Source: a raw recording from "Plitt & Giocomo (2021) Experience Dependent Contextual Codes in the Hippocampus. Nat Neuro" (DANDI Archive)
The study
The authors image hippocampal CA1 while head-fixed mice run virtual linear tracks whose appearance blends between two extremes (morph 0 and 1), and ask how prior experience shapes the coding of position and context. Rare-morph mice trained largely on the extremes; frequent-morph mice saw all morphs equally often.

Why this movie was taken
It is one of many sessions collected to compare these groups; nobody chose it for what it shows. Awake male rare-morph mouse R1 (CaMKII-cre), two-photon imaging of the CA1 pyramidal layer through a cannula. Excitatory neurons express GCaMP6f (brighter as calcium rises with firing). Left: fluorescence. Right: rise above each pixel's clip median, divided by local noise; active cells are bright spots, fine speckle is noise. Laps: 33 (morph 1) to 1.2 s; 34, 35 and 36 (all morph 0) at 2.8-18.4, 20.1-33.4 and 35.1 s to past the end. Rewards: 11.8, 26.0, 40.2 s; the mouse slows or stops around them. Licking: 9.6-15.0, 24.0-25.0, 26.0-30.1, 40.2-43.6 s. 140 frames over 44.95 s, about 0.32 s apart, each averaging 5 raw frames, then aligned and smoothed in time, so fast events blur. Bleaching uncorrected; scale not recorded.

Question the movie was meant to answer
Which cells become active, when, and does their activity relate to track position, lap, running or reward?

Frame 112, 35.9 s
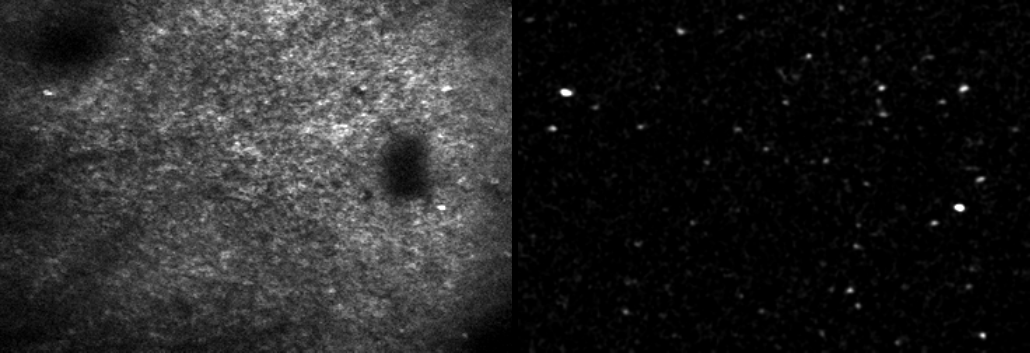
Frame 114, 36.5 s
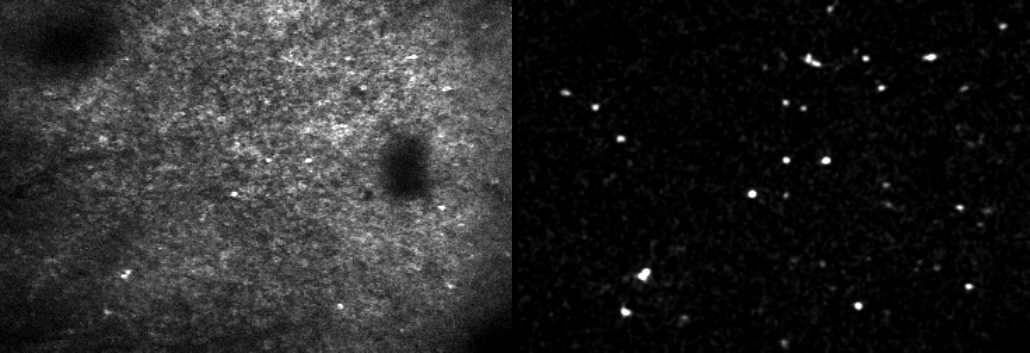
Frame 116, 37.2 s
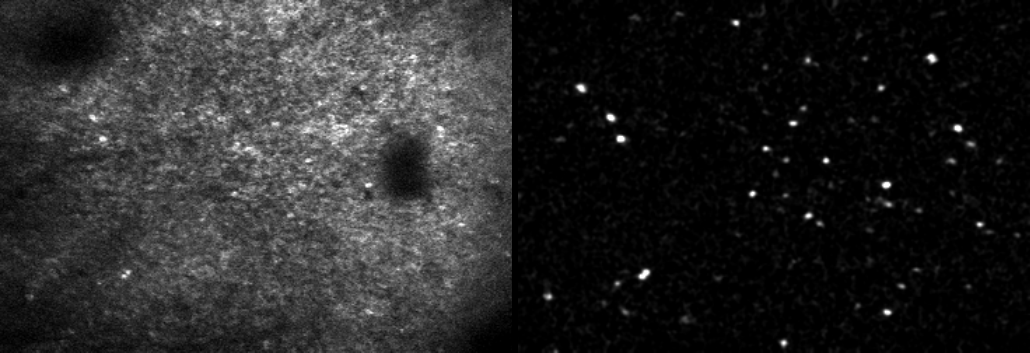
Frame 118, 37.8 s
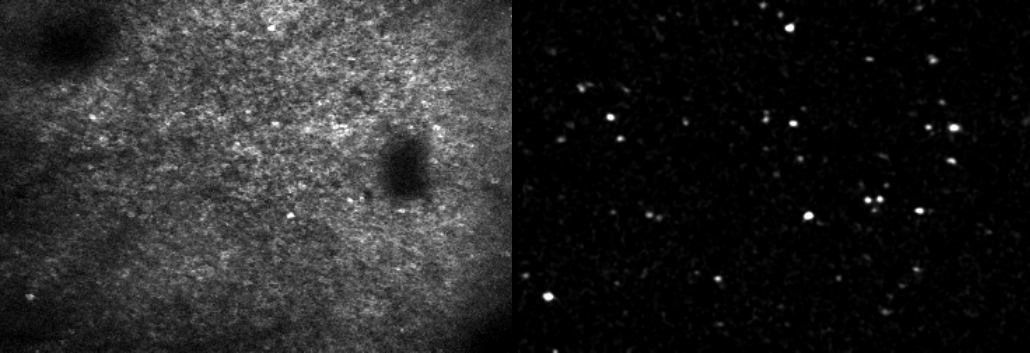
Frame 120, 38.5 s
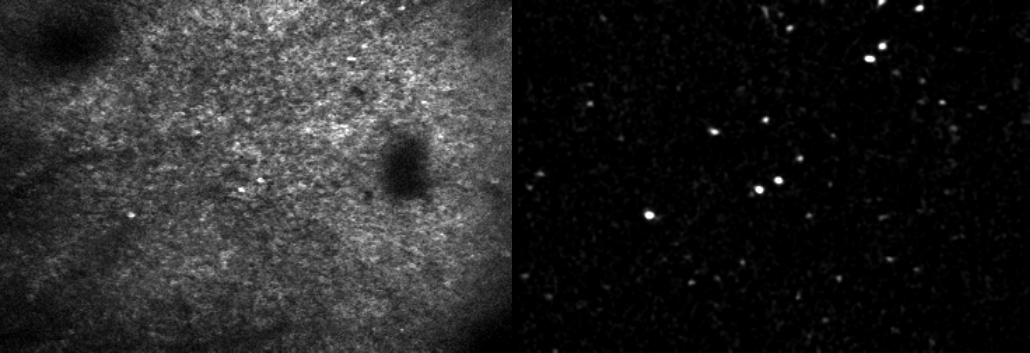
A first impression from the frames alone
CA1 drops a twice-repeated place sequence part-way into a lap with the same morph label. Frames: the start ensemble of laps 34 and 35 recurs to 35.9 s. From 36.5 s nearly all strong cells are different, the diagonal row fails to follow its order, and the mismatch lasts until reward. The new set turns over cell by cell, like an ordered map, and the tissue stays in register. Known: CA1 can switch coherently between stored maps. Inference: either the scene differed in a way the label hides, or an internal switch occurred in a constant scene, possibly to the morph 1 map. The switch came after the start code had run normally, so the maps may share their first tens of centimetres, or the deciding cue or decision came late.

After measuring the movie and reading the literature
Hippocampus swaps most of its map mid-lap
On one lap of a familiar virtual track, a mouse's hippocampus began with its usual sequence of active cells and then, about 40-70 cm in and within about 0.6 s, dropped most of them (35 of 42) for a different, larger set; why is unknown.

The tests that would decide the cause, lap 36's scene parameters and the session's other laps, could not be run. What follows is one lap in one mouse.

Place cells in CA1 fire in a repeatable order along a familiar track. Laps 34 and 35, both nominally morph 0, show this: position-matched similarity is 0.64-0.79 over 20-140 cm. Lap 36 joins the same diagonal of the similarity matrix and then leaves it. Up to 40 cm it matches at about 0.5; by 60-80 cm similarity is near zero and it stays at or below 0.11 to the reward. The loss takes about two frames, 35.9 to 36.5 s. The raw fluorescence panel agrees. Of 42 cells shared by laps 34 and 35, 7 fire in the lap 36 run. Instead 112 regions are active, against 71 and 76, and 82 were silent earlier in the clip. The tissue did not move. The observation is confirmed, with one correction: the old map is not wholly gone. Near 122 cm, 4 of 14-17 of its cells still fire.

The first reader suggested the morph 1 map, or maps sharing their start. A second session of the same mouse shows the same field. Its morph 0 lap matches laps 34 and 35, and the end of its morph 1 lap matches the end of morph 1 lap 33. Lap 36 opened in the morph 0-specific code: 0.32 against 0.02 for morph 1 at 20-40 cm, where those codes have already parted. Afterwards it did not match morph 1 (at most 0.06). Its residual match to morph 0 and to morph 0.5 came mostly from one cell. Mid-track morph 1 stability across sessions is untested.

I favour an abrupt change of ensemble inside the lap with an unchanged scene (about 55%), the internal trigger being inferred. A hidden scene difference or outside event is the main rival (30%); in mouse R3, laps of different morph also share code to about 160 cm before parting. Four cells of the usual departure set fire in the last frames, but ahead of their expected place, so a return is only a hint.

Among papers opened, the nearest describes place codes reorganising under identical cues as mice disengage, over about five trials and with fewer place cells. What is left as new is the onset within one lap in a running mouse, with more cells. The source paper could not be read, so whether it shows this lap is unknown.

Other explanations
1. Hidden scene difference, label error, VR glitch or other external event (30%). Not testable here. For: labels are nominal; the extra cells resemble a novelty response; R3's morph 0 and 0.5 laps share 0.17-0.25 to about 160 cm before parting, so late divergence between scenes does occur. Against: the code was morph 0-specific to about 40 cm, and position advances smoothly.
2. Stored morph 1 map (8%). Against: no match with lap 17; new cells active in its run window at 6 of 63, near random pixels at 5.3%. Caveat: cross-session stability of the mid-track morph 1 map is untested (only its end was), and even reliable morph 0 cells transfer at 13 of 46 against 6.8% for random pixels.
3. Disengagement or arousal (5% as a sufficient cause by itself). Speed 51-65 cm/s is within the range of other laps, and the mouse stopped and licked at reward; a brief arousal event is not excluded and could be the trigger.
4. Focus shift, motion or display processing (1-2%). Against: checks.
5. Reward site (239 v 334 and 283 cm) (under 1%). Laps 34 and 35 share a map with different rewards.

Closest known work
Nearest paper opened: PMC9076532 (Pettit et al. 2022; passages read). Same: mouse CA1 imaging in VR, place code reorganises under identical cues. Differs: tied to disengagement, within about five trials or 30 s, similar population activity, about 35% fewer place cells. Left as new here: onset inside one lap, in about 0.6 s, in a running and later licking mouse, with about 1.5 times the active cells (112 v 71 and 76).
Not opened, known from that paper's reference list and general knowledge: Low et al. 2021 and Sheintuch et al. 2020, on alternative maps in an unchanged place. Either might already contain mid-lap switches; not tested.
PMC6117099 (Posani et al. 2018; passages read): CA3 flickers between two known maps after a light-cue switch; cue-driven.
PMC7282808 (Sanders et al. 2020; passages read): theory of remapping as hidden state inference; could accommodate this.
PMC9065029 (passages read): context and drift over days. PMC13370420 (passages read): new CA1 map after an environment change.

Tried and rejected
Axial shift or motion: rejected. Screen light leak as a scene readout: uninformative. Delayed or displaced lap 34/35 sequence (best match at any position at most 0.11 from 36.5 to 41 s): rejected. Morph 1 map: not supported. Shared start of both maps: not supported. A complete switch: rejected, 7 of 42 shared cells still fire. Return to the old map: first hypergeometric p of 3e-5 was for a window chosen after looking; the scan in a check found 4 shared cells also in 4 of 620 windows during the switch (from larger reference sets of 14-17), and the match sits 20-45 cm ahead of the animal, so it is downgraded to a hint. ROI-level cross-session transfer is too weak to decide. The diagonal of new cells in the raster of a check is partly made by sorting on lap 36 itself and is not used as evidence of an ordered map.
Processing: 5-frame averaging and 1-2-1 smoothing blur the switch time; the panel's baseline is the clip median, so it cannot create cells present in one lap only, and the left panel shows the same. The clip is a 45 s excerpt: 'silent earlier' means within this clip only, and other morph 0 or morph 1 laps of the session may use the new cells.

